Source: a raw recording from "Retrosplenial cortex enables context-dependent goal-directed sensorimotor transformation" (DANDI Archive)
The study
Thirsty head-fixed mice learn to lick for water within 1 s of a brief whisker deflection, but only while one of two background noises plays. The authors image the left dorsal cortex and, in some sessions, aim a blue laser at one site per trial, to ask how context changes cortical activity between sensation and movement.

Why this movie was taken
It is one of many sessions, a calcium-insensitive and probably light-only control. Mouse PB195 (female, C57BL/6) probably carries tdTomato and no ChR2; the line is inferred. Brightness changes reflect blood, movement or stray light, not calcium. One widefield dF/F panel through the skull, single cells not resolved: anterior right, lateral up, midline along the bottom, top right corner outside the brain. Four 5 s trials are joined, so the picture jumps every 5 s; all are in brown noise (whisker not rewarded). Whisker deflections at 1, 6, 11 and 16 s, each with 1 s of laser: first at x 49%, y 17%, then twice at a control site just off the left edge, then at x 83%, y 60%. Five raw frames averaged per frame (0.1 s); each pixel's 25th percentile subtracted; scale -0.7% to +5.3%; no haemodynamic or motion correction. Pixels 27.8 µm before 2x enlargement.

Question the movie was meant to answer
Without a calcium signal, does brightness change around the whisker and laser events, and if so where and when?

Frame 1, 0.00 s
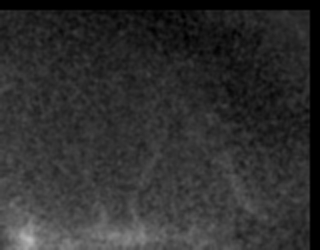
The left dorsal cortex of a thirsty, head-fixed mouse is in the second before a whisker deflection, in the noise where licking to that touch earns nothing. Its layers of neurons are fed by surface arteries, and veins drain largely toward the sinus along the midline. Whisker touch normally excites somatosensory cortex, then motor and frontal areas, and within about a second active tissue draws in extra blood. This mouse probably carries tdTomato, which is blind to calcium, so neuronal firing cannot brighten the signal directly. Haemoglobin absorbs the light, so more blood should dim the tissue and less should brighten it, while brain movement shifts vessel edges. The laser, probably without an opsin to act on, tests for stray light or heating.

For now the cortex is near its low baseline, with no focal signal at the coming lateral laser site. The medial strip is modestly raised, most strongly at its posterior end, and faint vessel-shaped streaks run toward it; anterolateral tissue is lowest. That pattern follows vasculature more than a whisker map, so blood content or slight displacement probably causes it. One frame cannot separate these, or show whether the mouse is moving.

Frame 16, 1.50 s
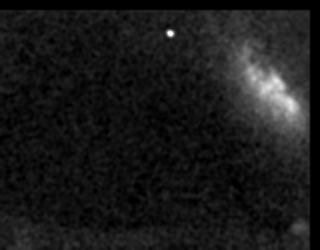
The mouse probably moves just after the whisker deflection, and almost the whole cortex changes with it. The frontal cortex's anterolateral border starts to brighten at 1.3 s and reaches about 4% above baseline by 1.5 s. With tdTomato blind to calcium, firing cannot report here; the likeliest cause is a startle or facial movement that shifts the brain or tissue at its edge, or lets in stray light. No lick response was recorded to this touch, so licking is unlikely. The band follows the brain's margin and has a patchy texture; rapid loss of blood there is possible but less likely.

In the same few tenths of a second the rest of the cortex dims by about 0.5%, whisker cortex no more than its neighbours. The medial strip, which had waxed and waned at roughly half-second intervals since the start, now loses most of its glow, and the frontal vessel streak disappears. So broad and quick a drop suits displacement better than whisker-evoked blood filling, which usually builds over about a second.

The laser spot is present from 1.0 s and stays compact, and its surround changes no more than the neighbouring cortex, as expected for direct or scattered light without an opsin response.

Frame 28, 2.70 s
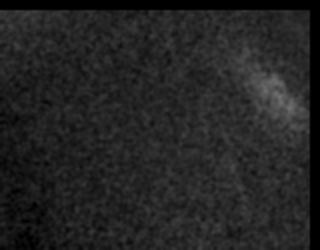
The frontal margin's surge subsides between 1.5 and 2.1 s, then returns weakly at 2.7 s, with no new touch or laser to explain it. A return along the same border fits repeated movement of the mouse better than a single whisker-evoked response, though the kind of movement remains a guess.

As the margin fades, most of the dorsal cortex brightens slightly, peaking near 2.3 s and then falling. The posteromedial corner does not follow: it dips to near the bottom of the scale at 2.2 s, while the rest is still rising, rebounds by 2.3 s and dips again by 2.6 s. The broad rise is too widespread for a whisker map, and probably reflects a brief drop in blood volume or a change in oxygenation. Extra blood drawn in by active tissue would more likely dim it. The quick dips in the corner need another cause, such as a small displacement or pulsation near the sinus. A thin vessel-like line brightens in frontal cortex, most at 2.4 s, and fades by 2.7 s, while a streak near the anterior midline is dark.

The laser spot disappears by 2.1 s without a clear local after-effect, supporting direct light rather than lasting heating or an opsin-driven response.

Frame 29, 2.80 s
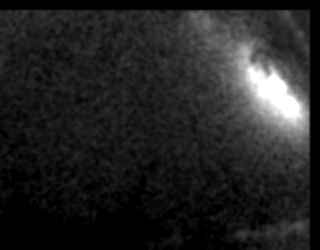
The mouse probably makes a sudden movement here. Within 0.1 s, the frontal cortex's anterolateral margin goes from its weak 2.7 s return to beyond the top of the scale, so its true peak is hidden. No touch occurs now and the laser has been off for about 0.8 s, so neither directly triggers this. Blood volume usually changes over roughly a second, too slowly for such a jump, and tdTomato cannot report a burst of firing.

The opposite side of the cortex changes in the same step: posteromedial tissue dims to the bottom of the scale, while a streak near the anterior midline, dark earlier, brightens. A line beyond the brain's margin also brightens. Opposite changes at separate edges, including outside cortex, fit a small shift or tilt of the brain, or altered lighting, better than local activity. The smooth halo in neighbouring frontal cortex is probably scattered light. Licking or a facial movement could be the cause, but neither is visible.

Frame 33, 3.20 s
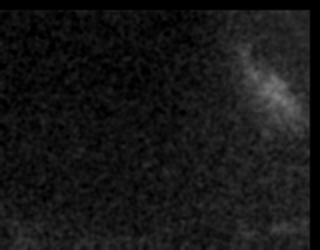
The mouse probably holds its shifted position for about 0.3 s and then relaxes. The frontal cortex's anterolateral margin stays beyond the top of the scale from 2.8 to 3.0 s, keeping the same jagged outline, then drops sharply by 3.1 s and is only a faint band at 3.2 s. The posteromedial cortex recovers from its dimming as the margin falls, starting at its posterior end by 3.0 s, and the anterior midline streak fades with them. This linked, nearly reversible change supports displacement or tilt over separate local blood responses. A burst of licks is also possible, because saturation and 0.1 s averaging could hide a fast rhythm.

The lateral cortex brightens along its edge at 2.9 s, then falls below its 2.8 s level by 3.2 s, leaving the medial strip slightly brighter. That reversed gradient could be a small overshoot as the brain settles, or the beginning of a blood-volume rise after movement; the next second may tell them apart.

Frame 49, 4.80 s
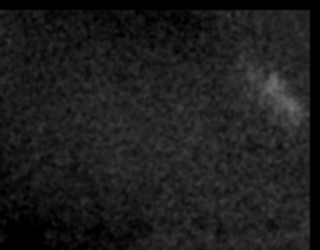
The cortex probably loses some blood, or shifts its oxygenation, then recovers. Tissue brightens broadly from 3.5 s, is brightest near 4.0 s and returns close to baseline by 4.8 s, a pace that suits vessels better than a sudden movement. Thin lines running toward the midline stand out most at 4.3 s, as the surrounding tissue fades. They probably mark vessels carrying less absorbing blood, although slight displacement could also expose their edges. This weakens my suggestion that 3.2 s began a blood-volume rise; settling after movement fits better. A similar brightening followed the 1.5 s margin surge, but two examples cannot establish that movement causes it.

The frontal margin stays dark while the cortex is bright, is darkest at 4.7 s, then brightens within 0.1 s at 4.8 s without a touch or laser, so the mouse has probably moved again. The posteromedial corner dips at 4.1 to 4.2 s, recovers by 4.4 s and darkens again by 4.7 s. Both dips start without a margin surge, and the first reverses within 0.2 s, too fast for simple blood filling. Breathing could nudge or pulse tissue near the sinus: resting head-fixed mice breathe about 2.5 times a second [PMC6893036]. Breathing is not recorded here.

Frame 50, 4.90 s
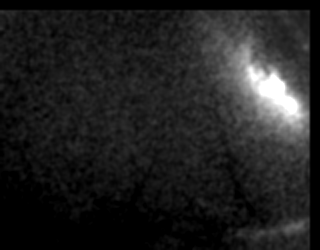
The mouse probably makes the same sudden movement it made at 2.8 s, again with no touch or laser to prompt it. In one 0.1 s step, the frontal cortex's anterolateral margin goes from a faint band to beyond the top of the scale, while the posteromedial cortex dims to the bottom and the streak near the anterior midline brightens. The weak band just before the jump also recalls 2.7 s, so the movement may build up briefly.

This repeat strengthens the case for one mechanical cause, such as brain shift or tilt, with licking or facial movement still a guess. Thin dark lines also appear in medial frontal cortex, running toward the midline. They are probably vessels whose edges have shifted, since blood filling would rarely change this fast. The posteromedial corner had already darkened by 4.7 s, just before the margin rose, so a separate influence, such as a breathing-linked pulse or local blood filling, may add to its dimming. The trial ends here, so recovery cannot be followed.

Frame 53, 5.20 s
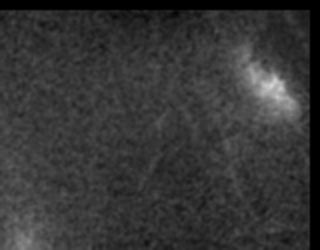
A new trial begins at 5.0 s, so the cortex did not simply carry on from 4.9 s. The mouse is probably already moving, or relaxing from a movement, a full second before this trial's whisker deflection and laser. The frontal cortex's anterolateral margin is beyond the top of the scale at 5.0 s, then fades through 5.2 s with the same jagged outline as before. Medial cortex starts dim and recovers as the margin fades, while the anterior midline streak disappears. The same linked pattern in a second trial points to a recurring shift of a fixed structure, and shows that it needs neither touch nor laser.

Thin lines running toward the midline emerge slightly brighter by 5.2 s, probably vessels whose edges are displaced as the brain settles. The posteromedial corner brightens over the same 0.2 s, ahead of the rest of the medial cortex, as in the 3.0 s recovery. Lower blood content could add to this, but stray light from the coming laser cannot.

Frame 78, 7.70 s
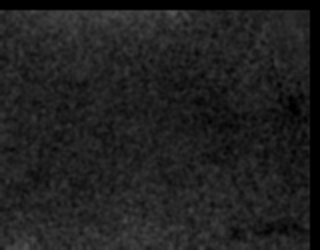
The cortex probably passes through the slow vascular phase that follows movement, then refills with blood. As the frontal margin goes dark, the rest of the tissue brightens by 5.6 s, with two vessels running toward the midline standing out. This third broad brightening after a margin surge precedes the touch, so it needs neither touch nor laser. The touch at 6.0 s brings no surge like the first trial's, which weakens the idea that touch reliably startles the mouse.

The cortex then dims broadly to near baseline by 7.1 s, laterally first. Rising blood volume fits this pace, and a touch contribution cannot be excluded, but no whisker-map focus appears. The off-edge laser leaves no clear glow.

On this slow decline, the posteromedial corner and the strip along the midline pulse, dipping at 5.7, 6.2, 6.7, 7.1 and 7.5 s, about twice a second and straight through the touch and laser. Central cortex shows no matching beat. Breathing probably drives it: regularly breathing head-fixed mice average about 2.5 breaths a second [PMC6893036], though an undersampled heartbeat is possible.

The margin is darkest near 6.7 s and largely recovers by 7.1 s, suggesting a small shift opposite to the earlier surges. The anterior midline streak darkens too but persists to 7.7 s, so venous filling may contribute.

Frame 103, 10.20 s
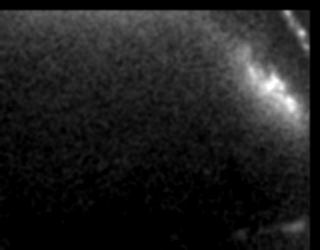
The mouse probably makes another sudden movement at 8.6 to 8.7 s, 2.6 s after the touch and well after the laser. The frontal cortex's anterolateral margin is still dark at 8.5 s, then just reaches the top of the scale at 8.7 s along its usual outline. Medial cortex drops to the bottom of the scale by 8.8 s and the anterior midline streak brightens, so this is the same linked pattern as at 2.8 and 4.9 s. The margin relaxes more slowly this time, through 9.0 s to baseline by 9.4 s.

Tissue then brightens broadly by 9.8 s, and a vessel running toward the midline in frontal cortex stands out. This fourth brightening after a margin surge strengthens the link to movement; arousal driving both is an alternative, and blood loss or altered oxygenation remains a guess. The posteromedial corner dips at 9.8 s while the margin is only faint, recovering partly by 9.9 s, too quick for blood filling alone.

A new trial starts at 10.0 s. By 10.2 s, before its touch and laser, the mouse has probably already moved: the margin is near the top of the scale, medial cortex is at the bottom, and the midline streak and the line beyond the brain are bright. This linked pattern has now appeared in all three trials.

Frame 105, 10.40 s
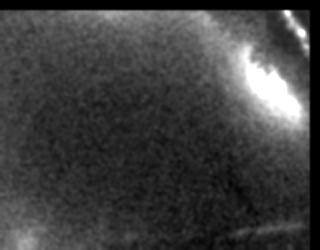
The mouse probably keeps moving, about 0.6 s before this trial's touch and laser, so neither can be the trigger. The frontal cortex's anterolateral margin climbs from near the top of the scale at 10.2 s to well beyond it by 10.4 s, keeping its jagged outline, and the line beyond the brain brightens with it.

The medial cortex does not follow the earlier pattern. It brightens while the margin is still rising, led by the posteromedial corner, which goes from the bottom of the scale to a bright patch in 0.2 s. The lateral edge rises too, leaving central cortex darker. My 3.2 s picture of one reversible shift or tilt is therefore too simple: the brain probably moves along more than one direction, or a light or blood change is superimposed. Blood alone would usually be slower than this.

The anterior midline streak becomes thinner and more continuous, and a dark line appears in medial frontal cortex, probably vessel edges being displaced.

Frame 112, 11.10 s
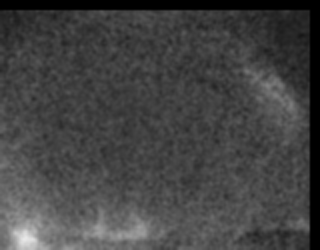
The mouse probably holds a moved posture for several tenths of a second and then relaxes, with the release starting before the touch and laser at 11.0 s. The frontal cortex's anterolateral margin stays beyond the top of the scale through 10.8 s, falls by 10.9 s and is a faint band at 11.1 s. The anterior midline streak fades with it and turns dark below, while the dark vessel-like line in medial frontal cortex disappears, as expected if the brain settles.

Other parts follow different timing. The lateral edge and the line beyond the brain fade by 10.8 s, while the margin is still saturated, supporting more than one direction of motion or an added lighting change. The posteromedial patch and a branched strip along the midline brighten by 10.5 s, weaken, then return at 11.0 to 11.1 s. Those branches are probably vessels draining toward the sinus, revealed by displacement or altered blood content. The return coincides with touch and laser, but the earlier rise means neither is needed.

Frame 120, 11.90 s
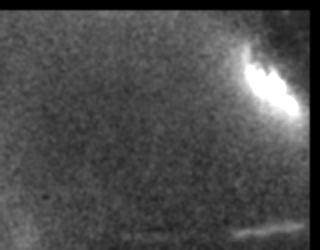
The cortex probably goes through the slow vascular phase after the earlier movement, then the mouse moves again. As the frontal margin darkens by 11.4 s, the remaining cortex brightens broadly to about 11.5 s and the midline branches fade. This is the fifth such brightening after a margin surge; it overlaps the touch, but earlier ones needed none. Vessels running toward the midline emerge in sequence, frontal at 11.2 s, central by 11.5 s and posterior by 11.6 s. A single rigid shift should expose them together, so changing blood content probably contributes.

The margin surges from 11.7 s and is beyond the top of the scale from 11.8 s, while central tissue dims and the anterior midline streak turns from dark to bright. That speed fits movement. It starts about 0.7 s after the touch, later than in the first trial, and the second trial had no prompt surge, so it need not be touch-evoked. No lick response was recorded to this touch, which argues against a late lick. The laser has been on since 11.0 s, so its onset is an unlikely trigger. The posteromedial corner stays raised, unlike at 2.8 and 4.9 s, so each movement probably differs.

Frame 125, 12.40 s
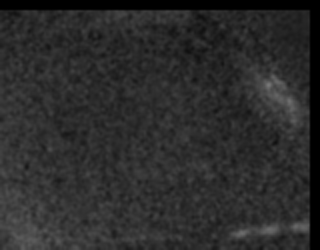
The mouse probably holds the moved posture until about 12.1 s and then relaxes over 0.3 s. The frontal cortex's anterolateral margin stays beyond the top of the scale, drops by 12.2 s and is a faint band by 12.4 s, with a similar jagged outline. It remains saturated just after the laser turns off at 12.0 s, so direct laser light cannot be maintaining it.

The rest of the cortex dims gradually, laterally as well as centrally, whereas medial tissue recovered as the margin relaxed at 3.2 and 5.2 s. Waning scattered light could explain the frontal part. Farther away, rising blood volume after touch or movement is possible, as is displacement; no whisker-map focus appears.

The anterior midline streak outlasts the margin and breaks into bright segments, unlike the earlier joint fading. It probably marks a vessel near the sinus that is still displaced or has altered blood content. The posteromedial corner dips at 12.0 s, recovers by 12.2 s and weakens again by 12.4 s. That is close to its half-second rhythm of the second trial, so breathing may be modulating it independently of the margin.

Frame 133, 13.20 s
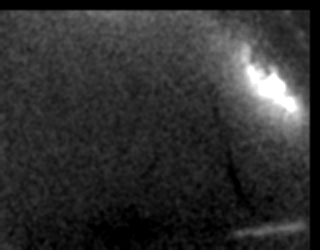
The mouse probably settles fully, then moves again about 2 s after the touch and 1 s after the laser ended, so neither is an immediate trigger. The frontal margin goes dark by 12.7 s while the medial cortex brightens slightly, most at its posterior end. This faint rise weakens my 12.4 s idea of growing blood volume; it could be a weak vascular phase or further settling. The anterior midline streak fades piece by piece until about 12.9 s, later than the margin.

By 13.1 s the frontal margin is bright again, the medial cortex has dropped to the bottom of the scale and the streak has returned, a linked change too fast for blood filling alone. The margin passes the top of the scale at 13.2 s, yet the posteromedial cortex is already recovering, as at 10.4 s, which again argues against one rigid shift. A dark line in medial frontal cortex sharpens meanwhile, probably a displaced vessel edge.

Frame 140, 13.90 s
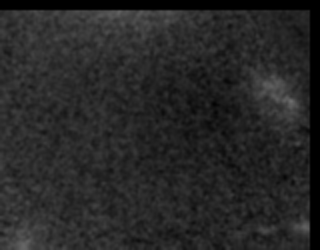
The mouse probably holds a moved posture for about half a second, then relaxes, with no touch or laser since 12.0 s. The frontal cortex's anterolateral margin peaks at 13.3 s, stays on a saturated plateau to 13.6 s and falls to a faint band by 13.9 s, but the medial cortex alternates faster. It sinks to the bottom of the scale at 13.3 s, recovers by 13.4 s as the posteromedial corner brightens, darkens again at 13.6 to 13.7 s and recovers by 13.8 s. The recovery I noted at 13.2 s was therefore only a brief partial rebound.

Those two low points are about 0.4 s apart, close to the beat of the same region when the margin was quiet in the second trial. Breathing riding on a held posture is therefore the simplest explanation. Licking fits less well: thirsty C57BL/6 mice lick about every 0.12 s [PMC3364982], which 0.1 s frames would blur or fold into a slower beat, and this region also beats without any surge. The dark vessel-like line in medial frontal cortex weakens only slightly at 13.4 s and fades with the margin by 13.9 s, so that vessel edge mostly follows the posture. By 13.9 s the anterior midline streak has broken into fading segments, while the posteromedial corner stays slightly raised.

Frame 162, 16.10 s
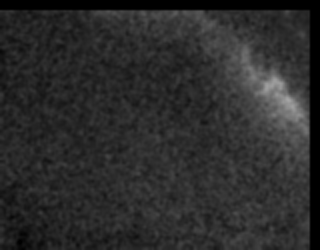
The cortex passes through the slow, probably vascular phase again as the movement bout ends. Tissue brightens by 14.3 s, most along the lateral edge, and a frontal vessel emerges, while the frontal margin darkens progressively to the trial's end at 14.9 s. This is the sixth broad brightening after a margin surge. The posteromedial corner dips at 14.2 and 14.7 s, and again at 15.2 and 15.7 s in the next trial, without a margin surge. This half-second beat matches the second trial and is probably breathing rather than slow local blood filling.

A new trial opens at 15.0 s with cortex already bright, its frontal and central vessels clear and the margin moderately raised. Bright tissue alongside a bright margin argues against one simple tilt producing both. Everything then fades over about 0.7 s, as expected if blood content recovers.

The margin begins to brighten again by 15.9 s and climbs through 16.1 s with its usual jagged outline, so the mouse has probably moved. The rise starts before the touch and laser at 16.0 s, so neither began it, though touch could have added to it. The frontal laser site, near anterolateral motor cortex, shows no compact spot, though scattered light may add to the neighbouring halo.

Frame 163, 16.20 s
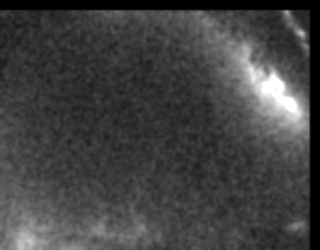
The mouse probably completes a movement that had already begun. The frontal cortex's anterolateral margin, brightening since 15.9 s, before the touch and laser at 16.0 s, passes the top of the scale along its usual jagged outline in one 0.1 s step. The line beyond the brain lights up, and a short segment of the anterior midline streak brightens. Laser light was already on at 16.1 s, so its onset cannot explain the jump, and its frontal site, near anterolateral motor cortex, still shows no compact spot.

The posteromedial corner switches from dark to bright in the same step, with a patchy strip along the posterior midline. It dimmed at 2.8 and 4.9 s but rose with the margin at 10.4 s, so the brain probably moves in more than one direction; blood filling would usually be slower.

The jump comes 0.2 s after the touch, so a startle may have enlarged it, but a touch-evoked lick is unlikely because no lick response was recorded. The early start, the second trial without a prompt surge, and similar surges that came unprompted all make coincidence plausible. Whisker cortex shows no focus.

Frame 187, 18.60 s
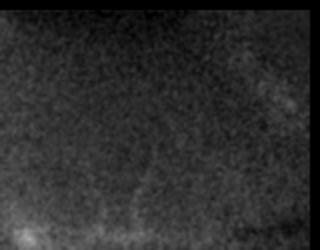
The brain probably stays partly displaced after the 16.2 s movement, with a prolonged change along the midline, until the mouse moves again at 17.8 s. The posteromedial corner and a branched strip along the midline brighten strongly by 16.5 s and stay high to 17.8 s, outlasting the laser, which ended at 17.0 s, so direct light cannot sustain them. Over the same time the frontal margin falls only partway and stays moderately bright, and the lateral edge dims near 16.6 to 17.0 s. Continued brightness at two separate borders favours a held displacement; reduced blood content near the sinus could add to the medial part.

Tissue brightens broadly near 16.4 s and again by 17.3 s, which I count as the seventh such rise after a margin surge. A frontal vessel stands out most between 17.2 and 17.6 s, so changing blood content may contribute.

The margin then jumps at 17.8 s and is beyond the top of the scale from 17.9 to 18.2 s, 1.8 s after the touch, while the medial patch collapses and the strip almost vanishes. By 18.6 s the margin has faded and the patch has partly returned, which suits mechanical recovery. Touch may have contributed earlier, but no whisker-map focus appears.

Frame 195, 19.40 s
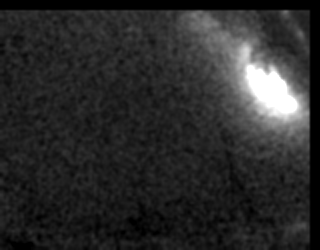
The mouse probably stays fairly still until 19.2 s, then makes another sudden movement, 3.4 s after the touch and 2.4 s after the laser ended, so neither is an immediate trigger. The frontal cortex's anterolateral margin rises by 19.3 s and is beyond the top of the scale 0.1 s later, with its usual jagged outline and the line beyond the brain bright. Posteromedial cortex falls from raised to near the bottom of the scale, the anterior midline streak turns from dark to slightly bright, and a dark vessel-like line appears in medial frontal cortex. This is the linked pattern of 2.8 and 4.9 s.

Before that, the posteromedial patch and midline strip almost vanish at 18.7 s, return by 18.9 s and dip again at 19.2 s while the margin stays faint. The half-second spacing matches the beat seen in the second and third trials, so breathing probably modulates this patch, by moving tissue or pulsing blood near the sinus. The cortex brightens only weakly around 18.9 s, so a broad vascular phase does not clearly follow every surge.

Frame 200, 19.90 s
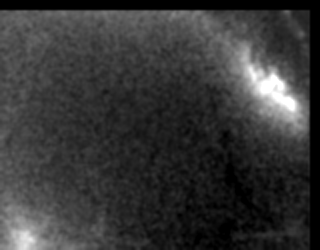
The mouse probably holds and briefly deepens its movement, then begins to relax nearly 3 s after the laser ended. The frontal cortex's anterolateral margin expands beyond the top of the scale until 19.6 s, stays saturated to 19.8 s, then breaks into patches by 19.9 s. The posteromedial corner, at the bottom of the scale at 19.4 s, is bright by 19.6 s and brightest at 19.8 s; posterior and lateral edges rise with it, leaving central and medial frontal cortex dark. This repeats 10.4 s and again argues against one rigid tilt. The anterior midline streak fades with the margin, but the dark medial frontal line persists, so that vessel edge probably remains displaced.

Across these four trials, this probably calcium-blind cortex changes brightness most at its frontal margin, often without touch or laser. No whisker-map focus appears, and only the first laser site shows a compact spot. Movement and blood could therefore mimic activity in calcium-reporting mice.

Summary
The dorsal cortex lies under surface vessels that drain largely toward the midline. If this mouse carries tdTomato, firing cannot brighten it directly, leaving blood, movement and light. It starts near baseline with a raised medial strip (0.00 s). Three kinds of change then recur. Within 0.1 to 0.3 s, the frontal cortex's anterolateral margin surges, probably because the mouse moves: at 1.3 to 1.5, 2.8, 4.9, 5.0, 8.7, 10.2 to 10.9, 11.8 to 12.2, 13.2 to 13.7, 16.2, 17.9 to 18.2 and 19.4 to 19.8 s. Posteromedial cortex often dims as it surges (2.8, 4.9, 8.8, 13.1, 19.4 s), but brightens at 10.4, 16.2 and 19.6 s, so one rigid tilt is insufficient. After many surges, tissue brightens broadly over about a second and then fades (near 2.3, 4.0, 5.6, 9.8, 11.5, 14.3 and 17.3 s), probably through falling blood content or altered oxygenation; the rise near 18.9 s was weak. Between surges, the posteromedial corner and midline strip pulse about twice a second (clearest 5.7 to 7.5 and 14.2 to 15.7 s), probably with breathing. The movie ends with the margin relaxing (19.9 s).

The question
Partly answered. Brightness changes markedly without a presumed calcium signal, mostly at the frontal margin and along the medial cortex. In trial one a surge starts 0.3 s after touch (1.3 s), as the rest of the cortex dims by about 0.5%. In trial three it starts at about 0.7 s (11.7 s), in trial two not until 2.6 s (8.6 s), and in trial four the rise begins just before touch (15.9 s) and jumps after it (16.2 s). Similar surges occur before touch (5.0, 10.4 s) and long after the laser (4.9, 8.7, 13.2, 19.4 s), and they also recur in a session of this mouse without laser, so neither is necessary. No lick responses to these touches were recorded. A compact laser spot appears only at the first site (1.0 to 2.0 s). No whisker-map focus appears. Four trials, without movement records or laser-free trials, cannot establish a touch-evoked effect or exclude weak scattered light.

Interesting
1. The cortex brightened broadly after about seven surges. Calcium-blind GFP in visual cortex also brightens by about 1% when mice start to run, attributed mainly to blood [PMC12119086], and faster breathing raises cortical oxygenation [PMC6893036]. The sequence is moderately convincing, the cause uncertain, and some rises overlap touch. Face video, pupil tracking and two-wavelength reflectance would test it.

2. The posteromedial corner and midline strip beat every 0.4 to 0.5 s through touch, laser and quiet, while central cortex does not. Head-fixed mice with regular breathing average about 2.5 breaths a second [PMC6893036]. I am fairly sure of the rhythm, less of its source: breathing-linked displacement, sinus filling, or a heartbeat folded by 0.1 s sampling. A nasal thermocouple and faster frames would decide.

3. Licking probably does not cause the surges. In the one trial of another session where this mouse licked for water, the frontal margin went dark instead of bright. One trial gives moderate confidence. A line in medial frontal cortex also reverses contrast, bright in the slow phases (5.6, 11.6 s) and dark in many surges (10.6, 13.2, 19.6 s), probably one vessel that shifts or changes blood content. Lick detection, body video and high-speed vessel imaging could separate these.

